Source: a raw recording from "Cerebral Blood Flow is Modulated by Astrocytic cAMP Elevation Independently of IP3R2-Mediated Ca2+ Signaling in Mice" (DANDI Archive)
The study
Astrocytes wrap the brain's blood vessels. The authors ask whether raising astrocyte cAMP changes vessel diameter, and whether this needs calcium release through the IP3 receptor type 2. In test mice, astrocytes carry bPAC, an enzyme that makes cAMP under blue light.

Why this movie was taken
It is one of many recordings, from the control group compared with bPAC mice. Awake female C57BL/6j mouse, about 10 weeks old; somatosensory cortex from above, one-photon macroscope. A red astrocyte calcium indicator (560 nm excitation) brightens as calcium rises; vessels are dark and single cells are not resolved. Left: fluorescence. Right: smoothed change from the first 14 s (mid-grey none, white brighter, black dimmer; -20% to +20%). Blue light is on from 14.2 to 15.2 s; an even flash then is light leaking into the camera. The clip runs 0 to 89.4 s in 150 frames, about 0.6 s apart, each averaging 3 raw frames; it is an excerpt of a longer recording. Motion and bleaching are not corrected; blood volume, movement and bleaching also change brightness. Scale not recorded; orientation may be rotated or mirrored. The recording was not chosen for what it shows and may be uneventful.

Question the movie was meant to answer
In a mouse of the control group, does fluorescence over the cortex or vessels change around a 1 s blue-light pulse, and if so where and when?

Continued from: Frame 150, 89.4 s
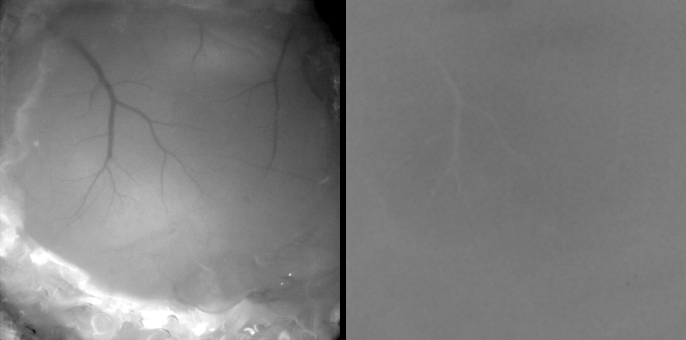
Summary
Astrocytes tile the cortex and wrap its vessels. Their indicator reports population calcium, while haemoglobin absorption reports blood content. In this awake control mouse, the astrocyte population probably produced five brief shared calcium rises, peaking near 6, 17, 48.6, 65.4 and 85 s. Each lasted a few seconds and brightened cortex by about 6-11%, up to 14-15% locally in the last, most strongly around the largest vessel tree. Smaller swings of three to five points, near 58.8 and 78 s, reversed so fast that changing blood content fits better than calcium.

Both vessel trees changed together, in rough proportion to their contrast, so neither can be called arterial. They were usually brighter than tissue while it brightened and darker while it dimmed, which fits less blood followed by more, or a signal along the vessels running slightly ahead of the tissue. The fourth event had almost no dark phase. Apparent calibre stayed steady within a few percent. Cortex sank to 2-5% below baseline between events but partly recovered, so bleaching alone cannot explain the troughs. The rapid declines probably mix calcium with blood absorption.

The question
Fluorescence did change around the pulse, but the movie only partly answers whether the light caused a biological response. At 14.4-15.0 s, cortex, vessels and tissue outside the window brightened together; this light leak was gone by 15.6 s. Cortex was then already four points above its pre-pulse level, rose to 6-8% at 16.8-17.4 s, most beside the largest trunk, and returned to about 1% by 19.2 s. Both trees turned bright at 15.6-16.2 s, more than just before the pulse, and dark by 19.2 s. Similar sequences occurred without light near 6, 48.6 and 85 s, so the response itself was not distinctive.

Its timing may still be linked to the flash through arousal. The tissue slipped briefly sideways at 15.0 s, as it did around the rises near 6 and 85 s. In two of three other awake control recordings, one from this mouse, cortex also rose to a peak at 18-19 s; in the third it did not. The same mouse under anaesthesia showed no slip, rise or vessel darkening after a longer pulse. This favours an awake-state reaction over direct indicator brightening or direct relaxation of vessel muscle by light (PMC5290324). Chance cannot be excluded in one trial.

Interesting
1. Brief sideways slips at 4.2, 15.0 and 82.8-83.4 s came one to three seconds before three calcium peaks. Movement or startle could release noradrenaline, which raises astrocyte calcium (PMC6981284). Confidence is moderate for the slips, low for the cause, since the third and fourth rises lacked a clear one. Pupil and locomotion tracking with adrenergic block would test it.

2. Vessel contrast followed the rate of tissue change (correlation about 0.76), and the window margin where the largest tree enters brightened up to a second early near 4, 63 and 81 s. Large draining and meningeal veins lose haemoglobin at locomotion onset in other work (PMC11931294), so the early brightening may be blood leaving. Endfoot calcium could also lead. Confidence is high for the pattern, low for the mechanism. A calcium-insensitive fluorophore with two-photon diameter imaging would separate them.

3. Calcium rises repeatedly favoured tissue around the largest tree (clearest at 65.4 and 84-85 s). This territory's astrocytes may be more active, or expression, blood volume or background light may differ. Confidence is moderate for the pattern, low for the cause. Haemoglobin correction and an expression map would help.

